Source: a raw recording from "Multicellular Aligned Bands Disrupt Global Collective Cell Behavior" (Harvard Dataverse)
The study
The authors confine primary pig aortic valve interstitial cells to small circular collagen islands, microcontact-printed on soft (~20 kPa) polyacrylamide gels, and study the cells' collective behaviour. The deposits also hold separate experiments: islands imaged about daily on days 1-4, and islands depleted of calcium with EDTA.

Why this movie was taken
It is one of several 50-frame time-lapses of untreated islands, made to follow an island continuously for about a day. Cell type is inferred from the paper. One island, nominally 400 µm across, fills the single panel. Grey is phase contrast; red is the authors' overlay, inferred to be propidium iodide (dead-cell nuclei), applied at the start according to the paper. Red brightness is uncalibrated and changes across the whole experiment, so fading does not mean recovery or clearance. No clock or scale bar: 30 min per frame (about 24.5 h) and roughly 1 µm per pixel are inferred. Culture age at the start is unknown; no stimulus is recorded. The crop follows the island; any black margins are outside the camera field. Grey was normalised per frame; abrupt whole-frame focus or shading changes are artefacts.

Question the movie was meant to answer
How do the shape, arrangement and movement of cells confined to a circular island behave over about a day, and where do dead-cell marks appear?

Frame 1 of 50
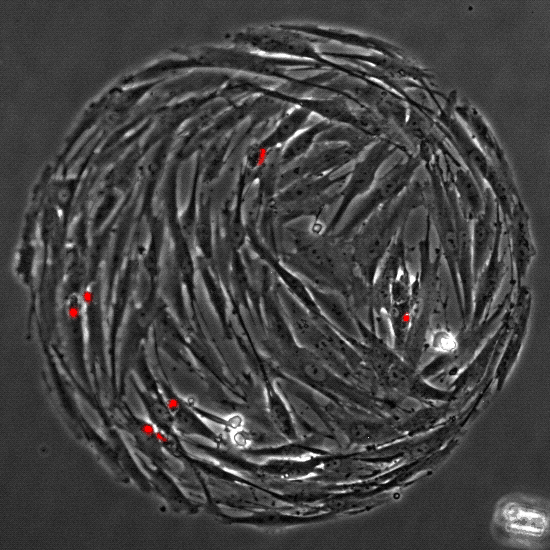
Valve interstitial cells, the fibroblast-like cells that maintain and remodel the aortic valve leaflet's matrix, have filled a collagen disc and settled into a crowded, ordered sheet. Each cell grips the collagen through integrin adhesions and pulls on the soft gel with actomyosin. In other cultures, such spindle-shaped cells align with their neighbours by contact and can couple mechanically through cadherin junctions. The bare gel offers them little to adhere to, so cells at the boundary have nowhere to spread outward.

That constraint already shows: rim cells lie long and thin along the circumference, in overlapping bands, while interior cells form streams that cut obliquely across the disc. A circular border cannot be matched by one uniform direction, so the streams must bend or meet at mismatches, as they do in the upper interior and right of centre. The sheet looks nearly continuous, with broader, flatter cells among the spindles.

About seven propidium iodide marks, probably nuclei of cells with failed membranes, sit mainly toward the left and lower-left periphery, with two farther inside. A few bright, rounded cells could be dividing, dying or loosely attached. The movie will test whether this pattern is stable or flows, and whether death follows it; one frame cannot show movement.

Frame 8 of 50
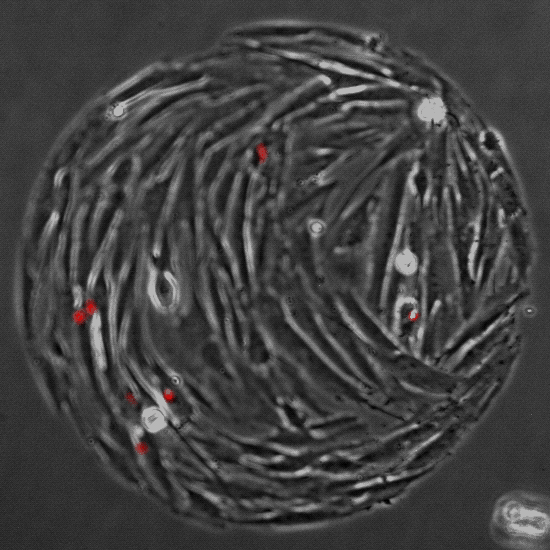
The island keeps its overall order over about 3.5 h while individual cells round up and respread within it. The oblique interior streams and circumferential rim persist, so neighbour alignment and adhesion to the collagen probably hold the pattern while its members turn over. The thicker, brighter cell borders partly reflect a focus change, so they are weak evidence of contraction.

Division probably explains some rounding: near the upper-left rim a cell rounds, becomes a doublet within a frame, then the pair is lost from view as if it flattened. The doublet at the lower left at the start also vanishes. The cell right of centre behaves differently, drawing in by frame 5 and staying round through frame 8, so delayed mitosis, detachment or death are all possible. A bright rounded mass newly appears at upper right, where streams converge.

About seven propidium iodide marks remain, with no clear new death. Two at the lower left separate beside a rounding cell, suggesting that living neighbours displace dead remnants.

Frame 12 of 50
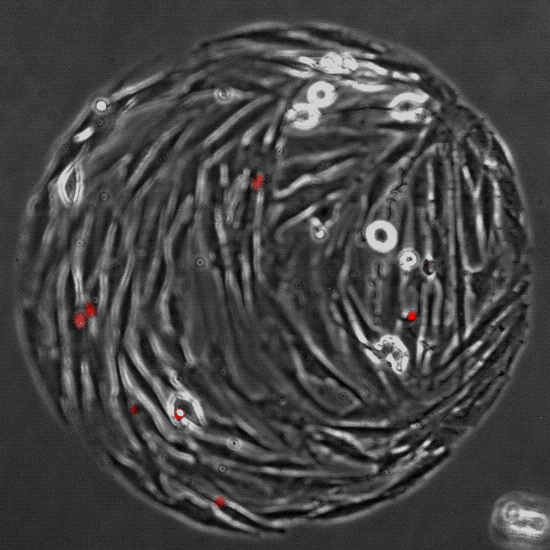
The sheet keeps its oblique streams and circumferential rim over another 2 h while many cells round and respread, now most conspicuously in the upper region. Mitosis probably explains several of these events: pairs of rounded cells appear at lower centre and beside the left-hand dead nuclei, and both are lost from view within 30 min. Two more pairs have just formed near the upper rim. Neighbour contacts and collagen adhesion apparently let cells rejoin without erasing the local alignment.

The long-rounded cell right of centre instead shrinks, looks blebbed at one point, and never respreads; it is now clearly smaller than the rounded cell beside it. That weakens delayed mitosis and favours death or detachment. A dark body with a trace of propidium iodide signal lies next to it in the last frame only. Similar dark clumps come and go over the bare gel nearby, so it is probably drifting debris and not yet evidence of a new death.

The sheet also moves unevenly. The lowest propidium iodide-marked nucleus travels steadily along the rim toward the bottom, about a fifth of the island's diameter, probably carried by living neighbours. The left-hand pair barely shifts, so this is local flow, not rigid rotation.

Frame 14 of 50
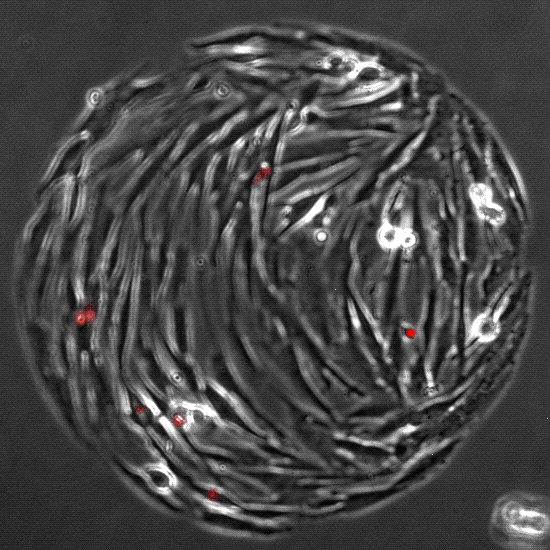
Cell division now probably accounts for much of the rounding, as the sheet absorbs it without losing order. On the upper-left rim a swollen cell becomes two bodies stacked along the circumference, then both flatten into the band within an hour. Beside a dead nucleus at lower left another cell becomes a doublet and begins to flatten. A doublet has just formed near the right rim. In other tissues elongated cells often divide along their long axis, which would place daughters in line with their neighbours. Most of the rounded upper cells have also respread along local streams.

The small, long-rounded cell still has not respread and carries no propidium iodide signal. The dark body seen beside it has gone, as drifting debris would. About seven propidium iodide marks remain, with no clear new death.

The bottom nucleus advances, then reverses past its starting point, so its earlier steady travel was not persistent one-way flow; neighbouring cells probably push or drag it both ways.

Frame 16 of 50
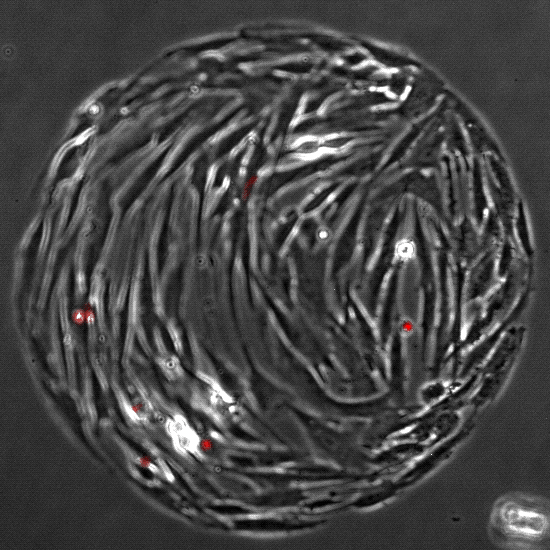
The sheet shows fast division and respreading inside a lasting alignment. In the upper interior, a spindle beside a small round cell becomes a doublet within 30 min, and thin arms fill the spot 30 min later. The swollen cell near the right rim turns into a lobed pair and then spreads, and the doublet above it has already flattened among parallel spindles. At lower left, one doublet comes and goes and another has just formed. Mitosis is the likeliest explanation; DNA is not labelled. Meanwhile the long-rounded cell right of centre stays round, while its larger rounded neighbour apparently respreads.

Near the lower-left rim, the cells seem to slide past each other. The outermost propidium iodide-marked nucleus continues its reversal along the rim, while one farther in drifts the opposite way and a third barely moves. Local pushing by dividing and crawling neighbours probably carries them, though 30 min gaps make their identities provisional. The upper remnant is drawn into a thin streak along the stream. About seven marks remain, with no clear new death.

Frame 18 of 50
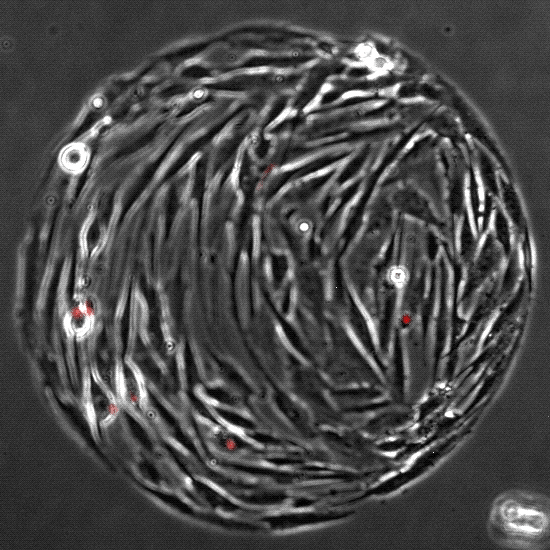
The sheet keeps cycling cells through rounding and respreading without losing its streams. On the upper-left rim one cell shortens from a spindle to an oval, then to a sphere within an hour, probably dismantling its adhesions and stiffening its cortex for mitosis. Another rounds within 30 min beside the left-hand dead pair, and a bright doublet forms at the upper-right rim. The lower-left doublet does the reverse, stretching along its stream, then disappearing among spindles; the upper-interior pair flattens too.

Two small round cells right of centre stay round but drift in different directions, consistent with weak attachment.

The outermost lower-left propidium iodide-marked nucleus continues up the rim by about 50 µm, taking the island as 400 µm across, with some 35 µm of that in the first 30 min. That is fast for fibroblast crawling, so a recoiling or respreading neighbour may have pulled it, if it is the same nucleus. The innermost moves oppositely; the left pair stays put. About seven marks remain, with no clear new death.

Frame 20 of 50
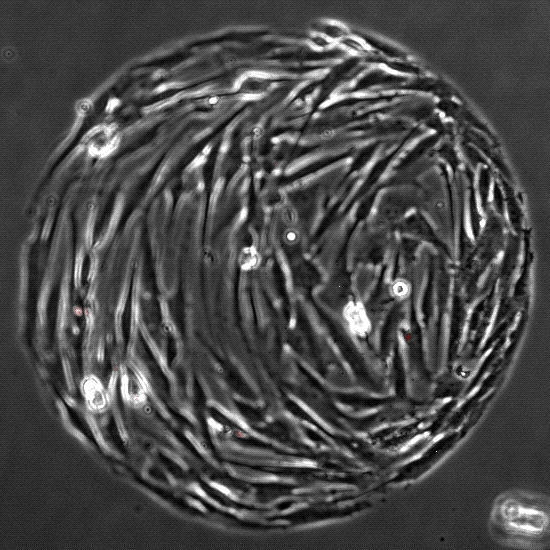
The sheet is in a burst of probable mitoses, several of which finish within an hour without breaking its streams. The upper-left sphere, read earlier as premitotic, bears that out: it becomes a lobed pair in 30 min and is flattening by 60. Farther down the left side, a spindle gives way to two round bodies stacked along the stream, which then vanish among aligned cells. Right of centre, another lobed pair replaces a spindle within 30 min, and two cells round at lower left. The upper-right rim doublet apparently stretches along the boundary.

Near the island's middle, a teardrop-shaped cell retracts its long tail and becomes a lumpy sphere; division or blebbing death are both possible.

The long-rounded cell right of centre and the propidium iodide mark below it drift about 10–15 µm together toward the bottom, probably carried by one local stream. The outer lower-left mark continues up the rim. Dimmer marks do not show clearance, and no new death is clear.

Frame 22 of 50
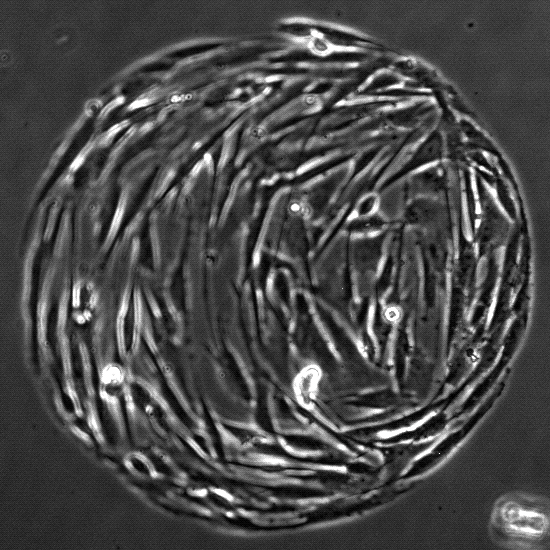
The sheet completes several of its probable divisions while its streams keep wrapping around a flatter region right of centre. The lobed pair there loosens within 30 min and is lost among spindles by 60. In the upper interior, a swollen spindle becomes a lobed cluster, then flattens over the same hour. The pair at the upper rim elongates along the boundary, where collagen ends. At lower left, the stacked doublet gives way within 30 min to a single sphere, which then pairs with a darker body below it; whether this is a respreading daughter or another cell rounding in the same place is unclear. The swollen neighbour around a dead nucleus stays round for the first 30 min, then respreads, so rounding there need not mean division. A new bean-shaped cell rounds within 30 min below the centre.

The lumpy mid-island sphere is lost from view without an evident remnant, so respreading now seems likelier than death. The two persistently round small cells drift about 20–25 µm in opposite directions across the flatter region, which hints at local shear or circulation but cannot establish it.

Propidium iodide is no longer discernible, so deaths cannot be counted here; the debris at the left-hand site persists.

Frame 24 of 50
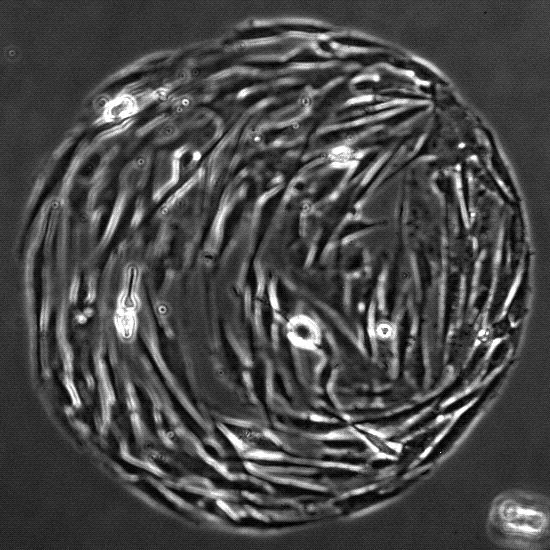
The sheet finishes one set of probable divisions and starts another, scattered rather than synchronous. The lower-left round pair and the round cell near the rim below it are lost among spindles within 30 min. In the next 30 min, four cells round at separate sites: upper-left rim, upper interior, left side and below the centre. On the left, a spindle gathers into a bright body that still trails a thin tail along its stream, consistent with actomyosin rounding before all attachments release. The bean-shaped cell first becomes a dim, lumpy ring; the bright sphere now above it is probably a neighbour, though it could be the same cell displaced.

At the top rim, the round cell flattens and the tip of the outermost band advances roughly 30 µm along the boundary toward the left, mostly in the first 30 min, without spreading onto bare gel. The small round cell right of centre moves about 15 µm, then stops, arguing against steady circulation. Propidium iodide remains unreadable; the left-hand debris stays put.

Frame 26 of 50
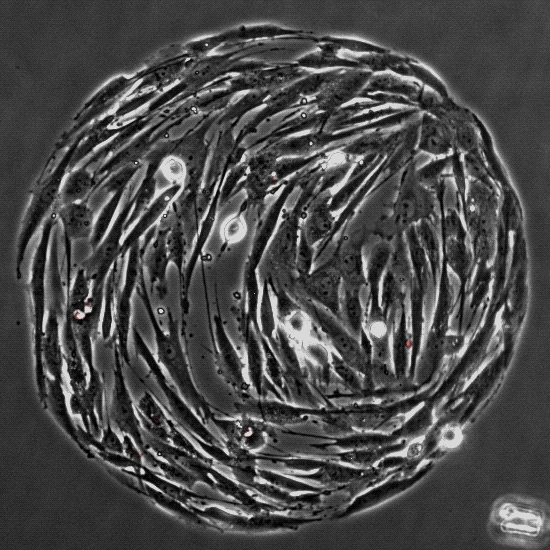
The sheet again takes rounding cells back while others let go, and its streams hold. The bright cells at the upper-left rim and on the left side are lost among aligned spindles within 30 min. Below the centre, the sphere breaks into a lumpy cluster, then two spreading bodies lie along the oblique stream, probably daughters.

In the upper interior, a spindle swells to a lens, then to an oval anchored at both poles by thin beaded strands. These resemble retraction fibres, which in other cells stay attached to the matrix through mitosis and can orient division; here they run along the stream. Another cell rounds nearby, and a third at the lower-right rim.

Sharper focus shows broad, flat cells with visible nuclei filling the region right of centre. Propidium iodide is readable again at about seven sites, with no clear net increase. The long-rounded cell there remains unmarked and barely moves, so its death is still unproven.

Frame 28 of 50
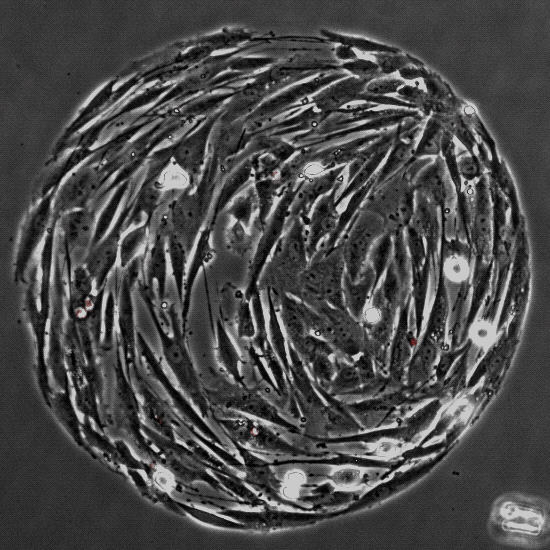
The sheet completes at least two probable divisions and starts more, now concentrated in its right and lower parts. In the upper interior, the oval tethered by beaded strands stays compact for 30 min, then gives way to two flattening bodies spaced roughly along the strands' axis, as expected if retraction fibres guided division. At the lower-right rim, the round cell becomes a pair and then stretches along the boundary. The likely daughters below the centre merge with broad, flat cells.

Not every division follows the stream: near the bottom, a lens-shaped cell lying along it becomes a doublet stacked across it. Two spheres newly appear on the right and another at the lower-left rim, where the outer propidium iodide mark drifts about 12 µm toward it.

At the top rim, the outermost cell keeps moving the way it had been advancing, leftward along the boundary. Its rear end pulls forward by about 25 µm, mostly in the last 30 min, and leaves long fine strands stretched back to the cell behind, probably retraction fibres, so a rim cell is crawling around the edge. About seven marks remain, with no clear new death.

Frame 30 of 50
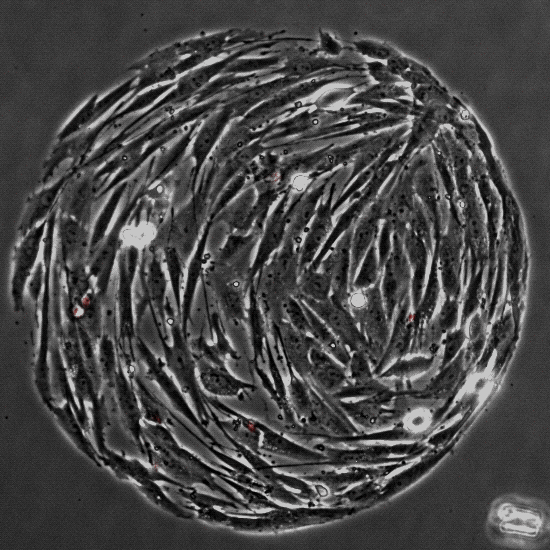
The sheet finishes nearly all the last group of probable divisions while fresh cells round on the left and at lower right. On the right, one sphere stretches along its stream within 30 min; the other becomes a pair stacked along the rim, then flattens. The bottom doublet is already lost among spindles by 30 min. On the left, a new sphere becomes a doublet lying across its stream, so division does not always follow local alignment. Another rounded body below the middle comes and goes within the hour. At lower right, a compact dark cell becomes a sphere in 30 min.

Right of centre, a cell edge pulls away leaving fine strands, probably retraction fibres, while a spindle settles crosswise below. Nearby, the long-rounded cell and the propidium iodide mark shift about 15–20 µm away from the bottom, mostly in the first 30 min, reversing their earlier shared drift; local back-and-forth transport fits better than circulation. In the upper interior, another compact round cell, in place for about 3 h, has neither split nor respread. About seven marks remain, with no clear new death.

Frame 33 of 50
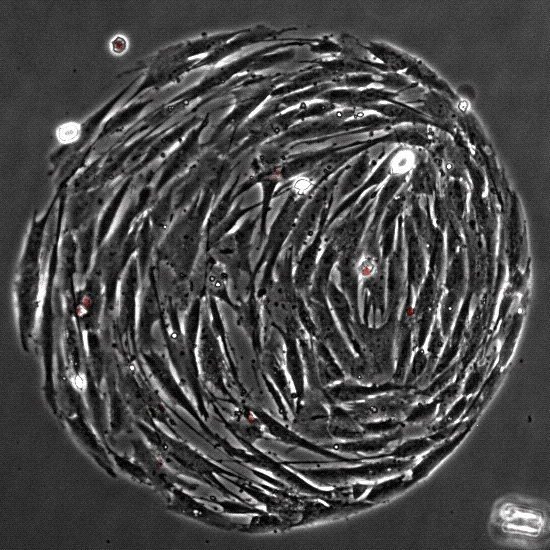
The sheet shows its first clear death. The long-rounded cell right of centre, smooth and unmarked for about 13 h, loses its bright outline and turns granular by frame 32, with the first trace of propidium iodide inside it, and carries a clear mark by frame 33. The change in texture argues against a mere stain-brightness shift: its membrane has probably failed, late after it stopped gripping the collagen. Detachment-induced apoptosis ending in secondary necrosis is possible, but unproven. It sits inside the island, making about eight marks. The marked cell off the island shifts abruptly over bare gel, so it is probably drifting debris.

Probable division continues. The crosswise spindle below becomes a lobed pair within 30 min, its lobes stacked across its former long axis, and is flattened by 60, as is a doublet near the upper rim. A lower-right rim cell rounds, becomes lobed, then respreads. At upper right, a swollen spindle becomes a sphere in the last 30 min, while spindles that had fanned out from there now arch past it, apparently easing the mismatch. An upper-left rim cell has rounded or come loose.

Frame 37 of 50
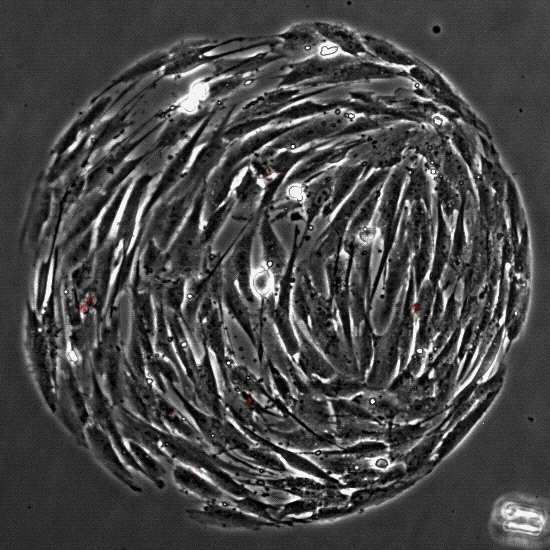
The sheet thins locally: below the upper-interior dead remnant, aligned cells draw apart around smooth, lens-shaped patches, which widen from frame 34 to 36. They resemble the gel outside the island, so they are probably exposed collagen, opened by cells contracting or sliding apart, though very thin lamellae could look alike. Rim bands also slide apart at lower left, opening a notch, while the outer propidium iodide mark there rides about 30 µm along the rim toward the bottom.

The upper-right sphere travels about 40 µm toward the centre in an hour, then is gone 30 min later with no doublet seen. Such travel suggests weak attachment, so detachment is as plausible as division or respreading. A granular ghost, probably the newly dead cell, is carried about 30 µm toward the upper rim, ending near where the sphere vanished, so a collapsed remnant of that sphere is possible too. Its propidium iodide mark is no longer discernible, which does not mean recovery. No new death is clear.

The rounded upper-left rim cell apparently flattens into its band. In the last 30 min, a probable mitotic doublet forms near that rim and a large cell near the island's middle rounds with tapered poles along its stream. The marked off-island body drifts out of view, consistent with loose debris.

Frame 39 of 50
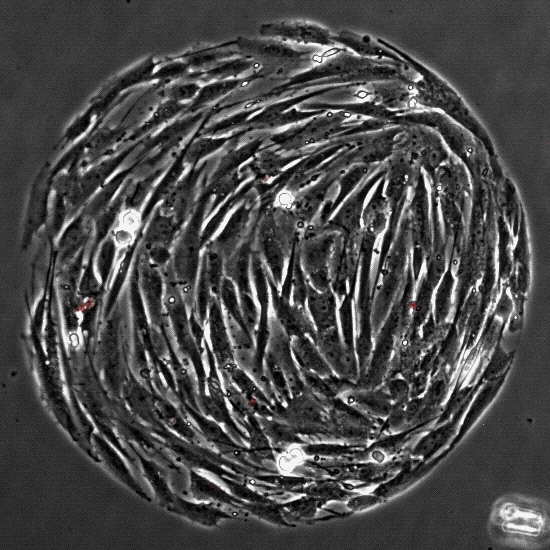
The sheet closes its interior thin patches within an hour, as broad cells spread into them instead of the gaps growing into a tear. Beside the upper-interior dead remnant, the right-hand patch has a sharp curved edge across it at 30 min, then a broad, flat cell with a visible nucleus. If it was exposed collagen, integrin adhesion and a lamella would suffice to reclaim it. A notch in the lower-left rim also closes, mostly in the last 30 min.

Probable mitosis continues: on the left, a cell rounds with tapered poles, then becomes two bodies stacked along its stream, and near the bottom a swollen spindle becomes a lobed pair. The upper-left rim doublet flattens. The large tapered cell stays lens-shaped for 30 min, then is lost among spindles with no doublet seen, so respreading without division is possible.

The granular ghost is still present at 30 min but no longer distinguishable by 60, perhaps shed or hidden. About seven propidium iodide marks remain, with no clear new death; the outer lower-left one, now faint, keeps moving along the rim, by about 15 µm.

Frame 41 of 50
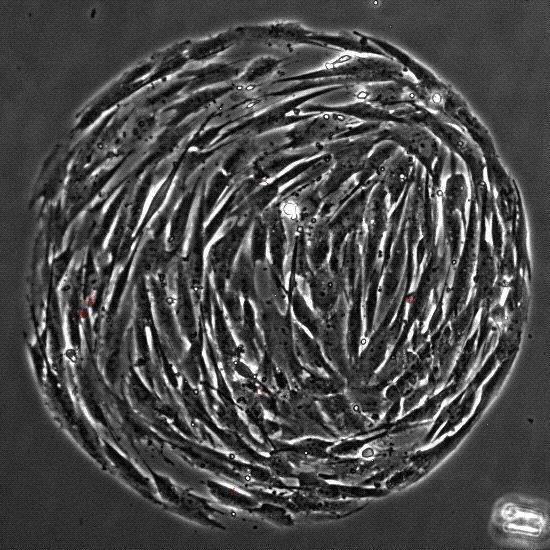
The sheet completes another round of probable divisions quickly. The left and bottom doublets are both lost among spread cells within 30 min, the bottom pair leaving small, dark polygonal cells that are probably reattaching daughters. At the right rim, a bright, lumpy sphere appears and is gone 30 min later, leaving two paler bodies in line with the boundary; division is likely, though a quick respread would look similar. The small round cell in the upper interior, compact for more than 8 h, instead stays round for the whole hour and creeps less than 10 µm; so long a rounding fits poor attachment better than mitosis.

Rim cells also repair the outline: the right-rim notch closes in the first 30 min, and the step in the top rim fills in during the second, giving a smoother edge. The lowest propidium iodide mark rides another 15 µm along the bottom rim.

Inside, spindles arch over at upper right and converge to a wedge in the lower interior. Spindle cells cultured in discs elsewhere kept just two such half-turn mismatches, as alignment with a circular border requires [PMC8767198]. About seven propidium iodide marks remain, with no clear new death.

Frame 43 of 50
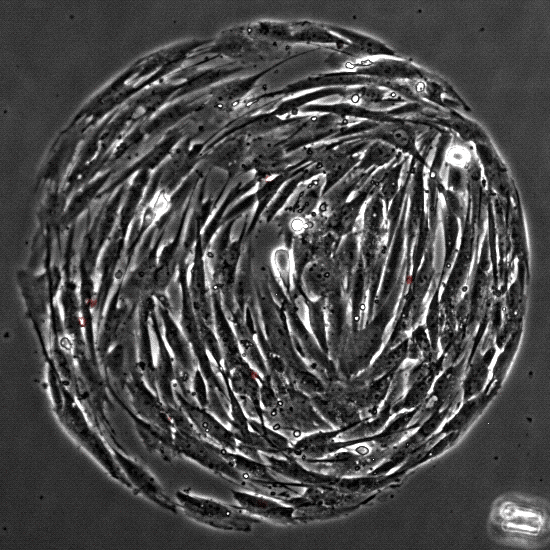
The sheet keeps dividing while part of its rim slides along the boundary. At upper right, where spindles arch over, a doublet and a separate sphere appear within 30 min; by 60 the doublet has been replaced by flatter bodies lying along the stream, while the sphere has become slightly oval. On the left, a smooth, swollen spindle rounds fully, then becomes a lobed body elongating along its original axis, probably in or just after cytokinesis. A new teardrop cell near the island's middle is pulling in, its tail still pointing down the stream. The small round cell above it shifts about 18 µm, then nearly stops, still without respreading.

At the lower-left rim, neighbouring cells advance together by about 25 µm toward the bottom, and a faint propidium iodide mark travels with them, directly supporting carriage by living cells. A smooth gap behind them lengthens, probably exposed collagen. About seven marks are readable, with no clear new death.

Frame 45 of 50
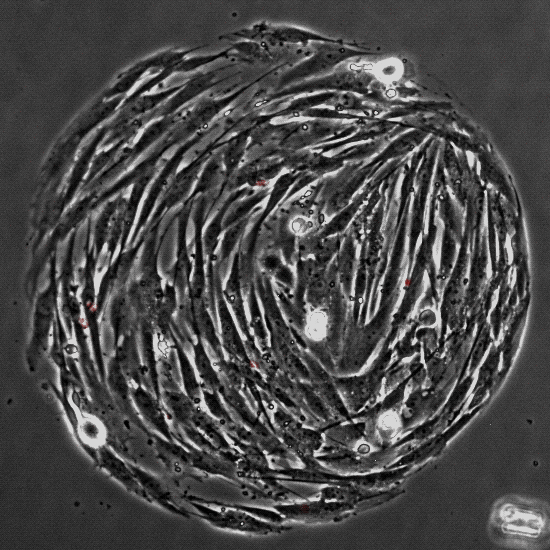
The sheet carries several probable mitoses through at once. The mid-island teardrop cell bears out its rounding: it is a tight doublet within 30 min, and by 60 two dark, compact bodies lie side by side with short arms, probably daughters regaining adhesion. The left lobed body is already lost among spindles at 30 min, and the upper-right sphere becomes two flattening bodies, then disappears into the fan of cells. Below the doublet site, another cell rounds within 30 min and is lumpy by 60.

Rim cells divide or loosen too. At the upper-right and lower-left boundary, swollen lens-shaped cells become spheres over the hour, the latter still tethered by a tail along the rim. The small round cell in the upper interior stays put without respreading.

The bottom propidium iodide mark rides about 33 µm farther along the rim, while the left-rim flap also extends downward, so the edge slides in a common sense here. The lower-left gap partly narrows. About seven marks remain, with no clear new death.

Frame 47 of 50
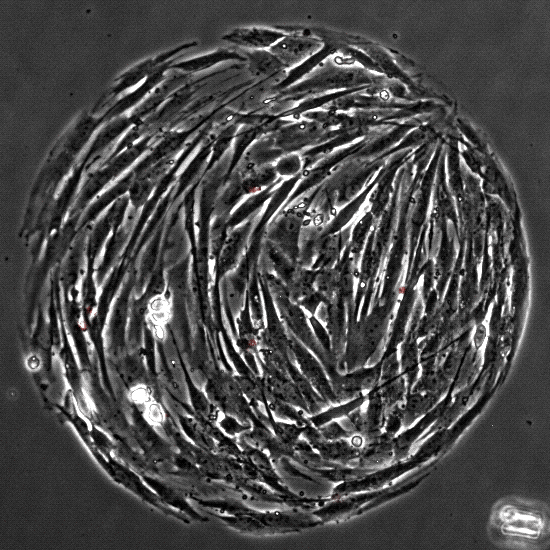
The sheet returns its last set of rounded cells to the streams while new ones round on the left and in the upper interior, so turnover continues without loss of order. At the lower-left rim, the tethered sphere becomes a doublet within 30 min, then flattens along the boundary by 60, supporting division there. The spheres at upper-right rim and lower right and the lumpy mid-island cell are already spreading at 30 min. On the left, a cell swells, then becomes a lobed stack along its stream; below it, two bright bodies appear in the last 30 min, probably daughters. The faint propidium iodide mark beside them predates their rounding, so it does not report their death. In the upper interior, a different cell draws up into a smooth, dark round body.

The small round cell nearby, compact for about 11 h without respreading, collapses within 30 min into a lumpy remnant. That repeats the shape change of the earlier death, but without propidium iodide death remains only probable.

The bottom mark rides another 25 µm along the rim, continuing that edge's slide, and the lower-left gap closes. About seven marks remain, with no clear new death.

